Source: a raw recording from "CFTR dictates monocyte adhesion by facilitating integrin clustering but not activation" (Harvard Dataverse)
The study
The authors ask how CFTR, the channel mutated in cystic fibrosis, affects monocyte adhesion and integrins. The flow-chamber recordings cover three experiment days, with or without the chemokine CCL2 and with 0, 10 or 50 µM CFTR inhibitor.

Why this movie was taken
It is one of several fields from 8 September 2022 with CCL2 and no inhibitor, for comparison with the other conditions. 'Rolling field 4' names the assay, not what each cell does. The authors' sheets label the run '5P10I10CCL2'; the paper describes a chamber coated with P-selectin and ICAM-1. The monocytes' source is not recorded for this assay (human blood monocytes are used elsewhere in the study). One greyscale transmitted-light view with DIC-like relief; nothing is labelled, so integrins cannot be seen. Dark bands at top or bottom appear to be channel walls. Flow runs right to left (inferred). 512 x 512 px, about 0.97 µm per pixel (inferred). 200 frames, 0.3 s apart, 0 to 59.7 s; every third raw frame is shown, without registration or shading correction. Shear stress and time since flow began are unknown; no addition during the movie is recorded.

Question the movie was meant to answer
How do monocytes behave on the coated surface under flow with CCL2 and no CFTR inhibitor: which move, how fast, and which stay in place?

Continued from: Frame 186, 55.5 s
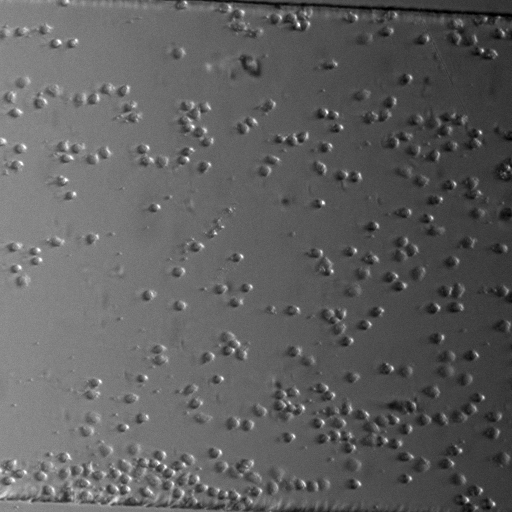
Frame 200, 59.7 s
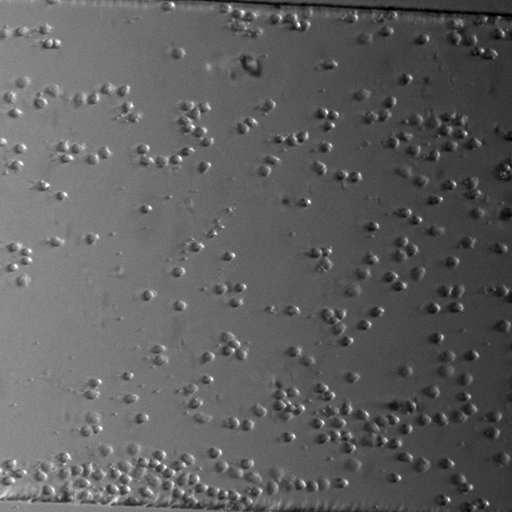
The monocytes end the minute much as they began, rolling or holding, with P-selectin bonds probably still turning over under the rollers. The ragged roller covers about 18 µm in 4.2 s (4.4 µm/s) against 8–9 µm for its rounder neighbour, so their difference persists, while most others creep 7–13 µm (2–3 µm/s). In the turning pair, the rear cell gains again (about 13–15 against 7–8 µm) and now touches the front one.

One roller near the lower crowd advances about 25 µm and meets a held cell; another, in mid-field, probably does the same. Neither has been there long enough to count as arrested. On the upstream side, two monocytes go from view without clear matches and probably detached.

Over the minute, most cells held, consistent with integrin–ICAM-1 arrest established before recording, though this is not proven. At the upper wall a cell still sits where a roller stopped at 19.5 s; this is the only convincing candidate for new arrest. At least nine cells that had held for 14 s or more let go. With CFTR uninhibited and CCL2 present, new arrest was therefore rare in this field, and loss of an existing hold was at least as common.

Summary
P-selectin bonds that form and break quickly probably let the monocytes roll. CCL2-switched β2 integrins gripping ICAM-1 could hold others still, but neither molecule is visible. A few hundred cells were on the surface at 0 s, and throughout the minute only about 8–10% of those tracked moved at 1 µm/s or more, mostly at 1–6 µm/s. Rollers passed or left held neighbours, although contact often slowed them; one stood nearly still behind a cluster for about 8 s before leaving at 23.4 s. Rollers also lost their tethers and were apparently caught again 30–100 µm downstream (2.1–2.4, 40.5 and 51.3–51.6 s). Holding was not permanent either. At least nine monocytes that had kept their place for 14 s or more let go: some vanished (14.7, 28.8, 41.7 and 42.9 s), others became rollers (23.1 s; the end of the curved mid-field chain from about 28 s). One roller along the upper wall stopped at 19.5 s and stayed for at least 19 s, the only convincing candidate for new arrest.

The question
Partly answered. With CCL2 and no inhibitor, about nine in ten tracked monocytes stay in place at any moment; the rest roll, mostly at 1–6 µm/s, with stretches at 7–9 µm/s and brief faster skips. The movie cannot show when or how the held cells stopped, whether integrins hold them, or what CCL2 or CFTR contributes. Another CCL2 recording of the same day, field 2, shows the same stretch of chamber: about 40% of its cells sit where cells sit here (4–5% expected by chance), so many held cells probably outlast one recording. Measured alike, the moving share was 2–7% and 17–22% in two other CCL2 fields, but 33–38% and 7–11% in two fields without CCL2. Fields differ too much for single ones to reveal an effect; that needs all replicates, known shear and time since loading.

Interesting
1. Creep foretells release. Eight held cells that later let go were already slipping at 0.06–0.17 µm/s in the first 14 s, against a median of 0.007 µm/s for 210 cells that stayed (95% below 0.034, first 18 s). A dwindling set of bonds, selectin or weakly activated integrin, could explain both slip and loss. Confidence is high for the difference, low for mechanism. Test: track creep and dwell time with β2-integrin or P-selectin blockade.

2. New arrest was rare. In neutrophils on P-selectin under flow, extension of β2 integrins over the cell needed at least 30 s (PMC9692129), so monocytes crossing the field may have had too little contact time. The one candidate stopped at the wall against held cells, where shelter could suffice. Confidence is moderate for rarity, low for cause. Test: follow single cells for minutes and image activated integrin.

3. Neighbouring rollers keep different speeds: the ragged cell outpaces its rounder neighbour from 52.2 to 59.7 s. Cells may differ in PSGL-1, microvilli or activation, though coating could vary. Confidence is high for the difference, low for cause. Test: label PSGL-1 and activated integrin, map the coating and track speeds.

